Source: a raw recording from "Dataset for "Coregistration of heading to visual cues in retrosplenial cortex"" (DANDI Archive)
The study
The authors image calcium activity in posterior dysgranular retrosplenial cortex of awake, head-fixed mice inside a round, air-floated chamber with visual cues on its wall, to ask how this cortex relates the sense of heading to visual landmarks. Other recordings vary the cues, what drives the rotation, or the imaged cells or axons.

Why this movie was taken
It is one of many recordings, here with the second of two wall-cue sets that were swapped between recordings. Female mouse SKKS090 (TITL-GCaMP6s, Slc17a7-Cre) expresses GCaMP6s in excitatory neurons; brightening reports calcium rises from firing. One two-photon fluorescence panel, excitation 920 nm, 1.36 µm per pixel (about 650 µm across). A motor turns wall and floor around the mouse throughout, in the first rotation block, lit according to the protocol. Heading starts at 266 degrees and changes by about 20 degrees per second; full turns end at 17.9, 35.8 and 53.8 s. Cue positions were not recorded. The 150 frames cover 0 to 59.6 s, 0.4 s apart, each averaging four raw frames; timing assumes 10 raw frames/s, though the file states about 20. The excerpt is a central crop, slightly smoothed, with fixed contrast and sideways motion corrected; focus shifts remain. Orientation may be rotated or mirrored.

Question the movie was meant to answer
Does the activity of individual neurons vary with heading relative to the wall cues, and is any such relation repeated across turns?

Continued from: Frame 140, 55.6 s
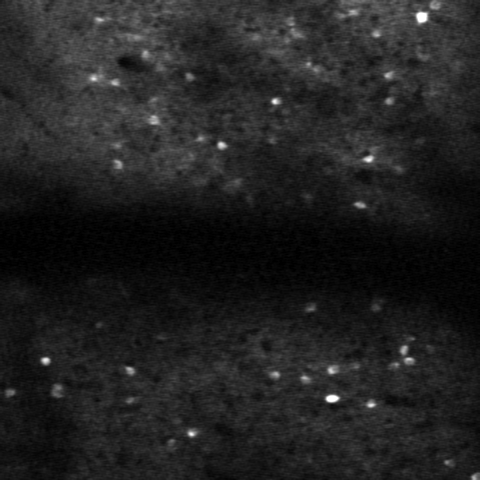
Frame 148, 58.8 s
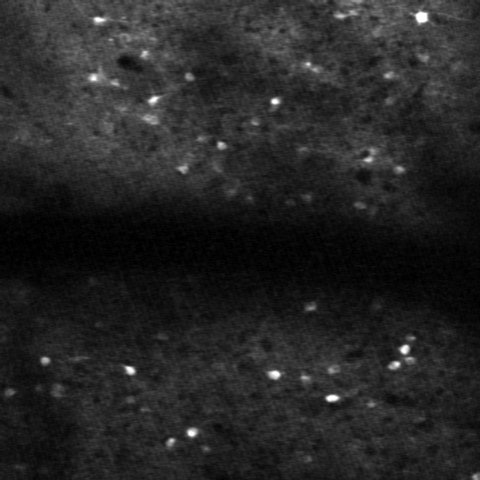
A soma with a thin process, between the small vessel and the dark band, probably fired again. It was faint to moderate until 57.6 s, then its soma rose by 58.4 s and its process, probably a dendrite, stood out by 58.8 s. It is the cell that climbed with its process from 4.4 to 6.0 s, at a similar heading. It showed no clear rise near 22.5 to 23 s, however, and was dark near 40.4 to 41 s, when the soma with processes that brightened was a different cell about 80 µm away. One return in three passes, with other bright periods near 10 to 15 and 52 s, argues against a sharp heading preference.

The triangular soma at the band's edge also rose between 57.2 and 58.4 s, roughly 70 to 80 degrees away from the heading where it fired near 26 s, so it too does not follow heading closely.

Across the band, the tight cluster's lower soma peaked near 56.8 s and faded as the upper one strengthened. The plane was drifting back then, so this exchange is probably depth; the third neighbour stayed bright, probably through continued firing. A soma farther along rose by 58.4 s while three nearby dimmed, where drift and calcium clearance cannot be separated.

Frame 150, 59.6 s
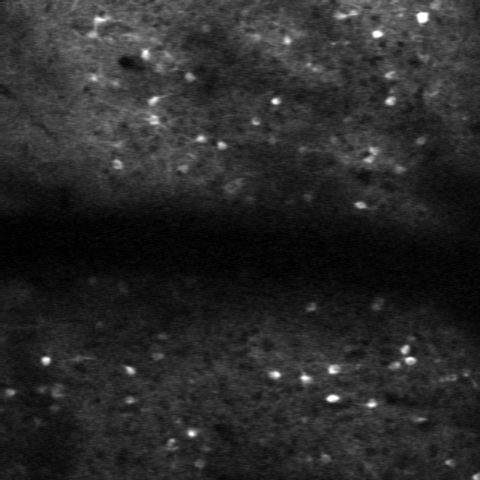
Many excitatory neurons on both sides of the dark band gained signal over these 16 degrees or so of turn, probably mixing new spiking with a depth shift. The best evidence for firing is a soma far from the band on the small vessel's side, faint at 58.8 s, bright by 59.2 s and sustained. It also brightened near 5.2, 23.2 and 41.2 s, so it has returned in every pass through this range of headings, within a few tens of degrees. It stayed dark near 34 s, when the plane was in a similar position, so depth alone does not explain it; but it was also bright near 26 and 53 s, so it is not active only here.

The plane clearly moved by 59.6 s: the neuropil took on its familiar shifted pattern, fine processes and new outlines appeared together, and the crescent-shaped soma near the band returned. Across the band, three somata around the steady, brightest one rose stepwise, while in the tight cluster one soma strengthened as two neighbours dimmed, the exchange that has accompanied earlier shifts.

This heading matches about 23.3 and 41.2 s, when many cells also gained signal while the plane was moving, but near 5.4 s in the first turn it was not. The shared brightening is therefore weak evidence for a heading-linked rhythm, and tuning is plausible for only a few individual neurons.

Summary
Excitatory retrosplenial neurons convert spikes into calcium rises that GCaMP6s reports slowly, so at 20 degrees per second each response spreads across tens of degrees. Visual and head-direction inputs, known from other work, could make such responses depend on cue-relative heading. Here only a sparse, changing subset was bright at any time. In the first turn, activity passed between single neurons (2.8–6.8 s and 10.8–13 s). Many first-turn responders faded after about 27 s, and partly different cells, such as the touching somata near 43.6–47.6 s, took over. Some responses were abrupt, such as the soma and fine processes that brightened at 52.8 s; others lasted many seconds, probably through continued spiking. Superimposed on this, the imaging plane repeatedly slipped into one and the same shifted position, near 1.2, 8.4, 15–16, 26, 34, 42, 49.6, 53–55 and 59.6 s. Each time some somata brightened, others dimmed, and the neuropil, including its dark unlabelled spots, took on the same new pattern.

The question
Partly. Individual neurons changed differently as heading changed, and because sideways motion is negligible each can be followed at a fixed position; but repeatable tuning is rare or weak. Across 100 somata, after removing the part that follows the plane, about six or seven repeated across the three full turns better than chance alignment would allow, where five are expected. Tuning as large as a cell's own fluctuations would have been found in only about half of cells, so weaker tuning could be missed. The best candidate, a soma far from the band on the vessel's side, brightened near 5.2, 23–24, 41–42 and 59.6 s, always at about 10–40 degrees, but also near 26 and 53 s. A soma beside the vessel rose faintly, strongly and moderately at similar headings in three turns. Against tuning, two different somata with processes, about 80 µm apart, account for the rises near 4–6, 23, 41 and 58 s, and neither is sharply tuned; the touching pair did not return at 29–30 s; the soma bright near 15 and 34 s failed near 51 s; and the triangular soma fired near 26 and 58 s, about 70–80 degrees apart. Cue positions are unknown.

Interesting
1. Many neurons dimmed together after 8.4, 26.4 and 43.6 s. Most of this is probably the plane returning, with calcium clearance added; the same shift also occurred at other headings, so it is not a once-per-turn rhythm. Such axial shifts accompany movement in head-fixed mice and distort apparent activity (PMC7318612). I am fairly sure of the shift, unsure what drives it. Body and pupil tracking and a calcium-insensitive second fluorophore would tell.

2. In the tight cluster across the band, two touching somata repeatedly exchanged brightness in step with the plane, so depth is more likely than competition through inhibition. A third member, faint before, became bright from about 45.6 s, which could be recruitment of a new cell or slow drift. My confidence in the first point is good, in the second low. Volumetric imaging would test both.

3. One soma far from the band on the vessel's side was the brightest for almost the whole movie, with a filled outline, but it shrank and lost about a fifth of its signal at the plane's largest excursion, 42.0–42.4 s. It may have high resting calcium, excess indicator reaching the nucleus, or sustained firing; display saturation hides smaller changes. Unsaturated traces, targeted electrical recording and a nuclear marker would distinguish these.

